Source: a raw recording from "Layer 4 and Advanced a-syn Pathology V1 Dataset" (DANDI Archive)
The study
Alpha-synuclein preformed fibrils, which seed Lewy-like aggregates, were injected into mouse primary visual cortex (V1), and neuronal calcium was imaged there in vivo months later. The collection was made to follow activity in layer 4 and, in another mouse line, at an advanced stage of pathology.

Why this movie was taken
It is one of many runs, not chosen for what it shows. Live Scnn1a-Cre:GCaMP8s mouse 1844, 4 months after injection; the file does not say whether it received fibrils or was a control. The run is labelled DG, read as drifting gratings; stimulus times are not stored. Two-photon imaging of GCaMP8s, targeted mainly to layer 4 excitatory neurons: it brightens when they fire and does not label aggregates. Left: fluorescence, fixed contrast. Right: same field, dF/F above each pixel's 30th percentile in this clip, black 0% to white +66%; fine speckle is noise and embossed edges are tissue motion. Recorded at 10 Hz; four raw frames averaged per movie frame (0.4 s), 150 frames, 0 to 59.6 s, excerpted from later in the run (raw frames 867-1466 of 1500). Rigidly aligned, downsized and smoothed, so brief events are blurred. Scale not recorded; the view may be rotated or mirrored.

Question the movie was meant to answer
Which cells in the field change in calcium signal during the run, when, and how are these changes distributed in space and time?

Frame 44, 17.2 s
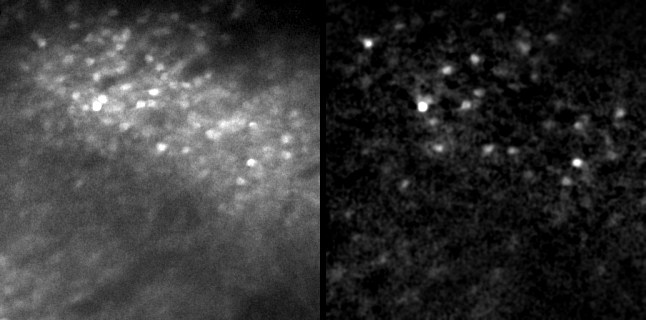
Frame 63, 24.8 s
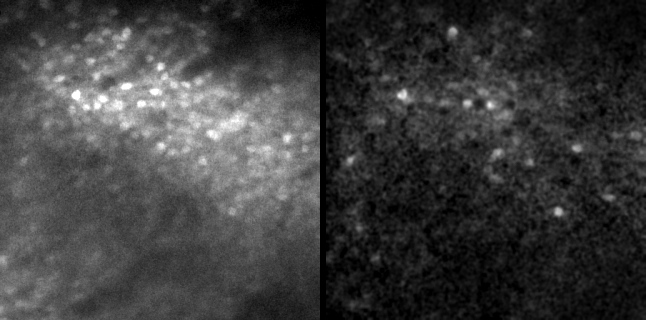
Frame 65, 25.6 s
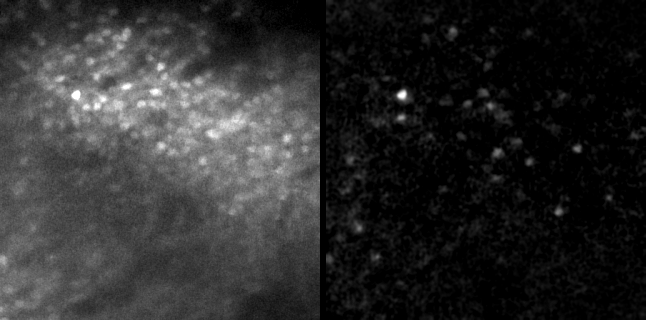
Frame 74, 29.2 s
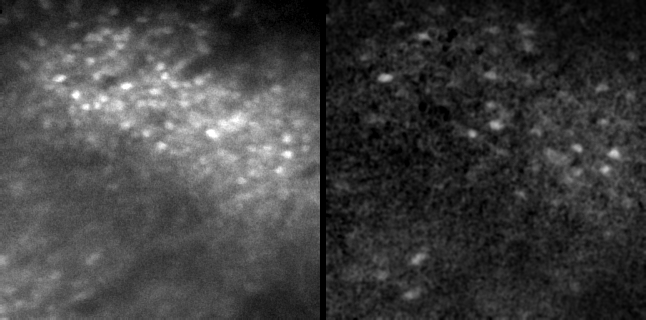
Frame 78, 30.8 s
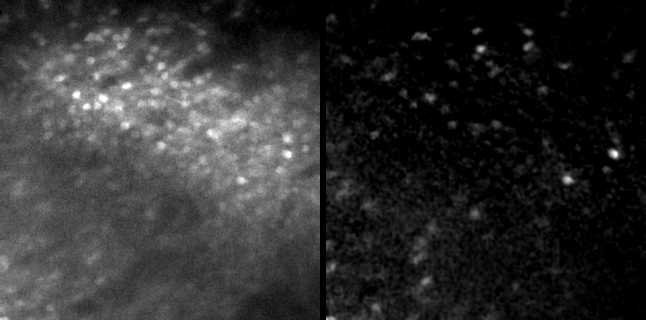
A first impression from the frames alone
The same scattered set of cells seems to return three times, at about 17-24, 40.8 and 52-56 s. Seen: the two mid-band neighbours active at 17.2-23.6 s lie at the same positions as two members of the 52.0 s trio, and again at 40.8 s, where one is weaker. One upper-edge soma is active at 16.4-23.6, 40.8 and 54.4-57.6 s. A weaker soma toward the outer end also appears at 17.2-22.0 and 40.8 s, and only faintly at 52.4 s. The notes treat these bouts as largely new memberships. Inference: part of the turnover may be replay of a stable assembly, through shared tuning to a repeated grating or recurrent coupling. This is compatible with a very low mean pairwise correlation. Identity was matched by eye on selected frames, so chance overlap among about 280 somata is possible.

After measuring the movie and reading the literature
Three visual-cortex cells light up together repeatedly
Three of five cells I followed in mouse visual cortex light up together again in every bout, while the wider set does not return beyond chance; a hidden four-second rhythm in all five grating recordings suggests, but does not prove, that repeated pictures drive them.

The tests that would settle the cause cannot be run: stimulus times, grating identity and a spontaneous run of this field are missing. What follows separates what is seen from what is guessed.

The first reader thought one scattered set of cells came back three times. Of six cells I could match to that description, three do: a mid-band cell, A, an upper-edge cell, U, and the neighbour of A, which is barely visible at 40.4 s. Their outlines stay put, and the image moves by half a pixel at most. The other three do not: one is silent at 40 s, one fires mainly at 20 s, and one appears only at 52 s. Over the field, 5 of 214 active cells take part in all three periods, where 4.4 are expected, and no excess of repeated trial sets survives a field-wide test. So there is no large set that returns.

The small group is more than a coincidence of selected frames. Partners chosen from the first 38 s remain correlated in the remainder for A, B and U (0.54-0.66 against a field mean near 0.14), though not for O3. Yet persistent pair structure is ordinary here: it appears in all six movies, including the spontaneous one. It cannot by itself show replay or stimulus drive. After removing shared signals, the 40.4 s return is also weak, at 0.3-0.7 standard deviations for A, B and U.

The clearest difference between runs is a rhythm. Mean cell power has its strongest local peak at 4.0 s in five of five grating movies and none in the one spontaneous movie. It survives removal of dark-pixel, neuropil and motion signals. Against a purely neural reading, dark pixels and the image shift carry the same rhythm in this movie; in the main movie its size scales with brightness, so a uniform light leak does not explain it, but one is not excluded in rec_16239347. Averaging could have folded a faster rhythm onto this period.

The rhythm is probably the grating schedule. That the returning cells answer it is inferred: 10 of 12 of their onsets fall near 4-s multiples, but these are six events, four of them near, which is not significant, and two clear rises are off the grid. Shared preference for some gratings is my best guess, at about 0.55; brain state or coupling remains open, and a link to alpha-synuclein is untestable.

Partly recurring V1 ensembles with a stable core are established (PMC8376248), as is salt-and-pepper tuning (PMC5078743). No source paper was found, and the record reports no result. What is left is one more ordinary example, and a probable stimulus clock for aligning these runs.

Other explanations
1) Coupling or shared brain state without a stimulus: about 0.25 as main cause (replay of a coupled assembly alone about 0.05). For: pair structure persists half to half in 6 of 6 movies, spontaneous r 0.19 (p=0.003), and 0.15 after removing the mean trace; many high-r pairs in the spontaneous run (727 of 29,646). Against: members drop out. Behaviour was not recorded in these files.
2) Chance overlap of active cells: about 0.15 for A, B, U; good account of the rest. For: bout overlaps at expectation; no field-wide triple excess. Against: held-out test for 3 of 4 seeds; 463 tight four-cell groups in main, 7 at most after shifts, but the spontaneous run also has 4,965 against 90, so this is not specific.
3) Motion, neuropil, light leak or display: about 0.05 for the cells' return. For: image shift itself has a 4-s peak in main (10.6 times neighbours) and so do dark pixels (35 times); B clipped in 55 frames and A in 25. Against: shifts are at most 0.5 px; A, B, U, O3 correlate -0.21 to 0.03 with shift; in main the 4-s amplitude scales with brightness (intercept -0.23 raw units, so not a uniform light leak), and cell results survive regression. In other6 the intercept is 7.84 and the slope flat, so a leak there is not excluded.
4) Alpha-synuclein effect: untestable, injection status unknown.

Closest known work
Nearest: PMC8376248 (opened, passages). Layer 2/3 V1 ensembles, found with circular shifts and Jaccard similarity during repeated 2-s gratings and spontaneous activity, recur with a stable core and changing members. Same: partial return of a core. Differs: layer, known stimulus times, weeks of sessions, not a fibril study. Left as new here: only an example in Scnn1a-Cre cells with unknown injection and stimuli.
PMC5078743 (opened, passages): similarly tuned mouse V1 cells are mixed salt-and-pepper, weakly clustered; explains scattered cells with shared preference. Tuning measured there, not here.
PMC6971207 (opened, passages): layer 4 Scnn1a-Cre V1 responses to repeated phase-reversing gratings, by one-photon endoscopy; question is familiarity.
PMC8643497 (opened, passages): fibril-seeded mice, somatosensory layer 2/3; correlations raised during whisking, not at rest. No gratings or recurring sets.
PMC11785254 (opened, one passage): cortical dysfunction after fibrils; no V1 cell sets found.
PMC5746254 (abstract only): stronger local connections among similarly responding V1 cells.

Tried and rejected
Onset Rayleigh test: 4 s passes the single-period threshold in 4 of 5 grating movies but also in the spontaneous run; not used. Lag-similarity amplitude against circular shifts: p=1.0 at 4 s in all six movies. I set it aside because shifting keeps each cell's own rhythm and long periods leak in. First surrogates had a wrap-around fault, corrected in a check. Trial response vectors: weak, best 0.19; 16 vs 40 s 0.17, 20 vs 40 s 0.08, 52 s in no top pair. Margin-preserving triple test run in three movies only: not significant in main, other6 or spontaneous. A check returned nothing; lighter run in a check. Field matching to this mouse's other runs: 0.11-0.16, like other mice (0.12-0.13). PMC4183303 not available.
Processing: four-frame averaging (0.4 s) and smoothing blur onsets and could fold a faster stimulus rhythm onto 4 s, so 4.0 s may not be the true period; the spontaneous run was processed the same way and lacks it. The 60-s excerpt holds only 15 cycles and a few bouts. The 30th-percentile baseline changes size, not identity. One optical plane, no depth projection; out-of-focus light is reduced, not excluded.

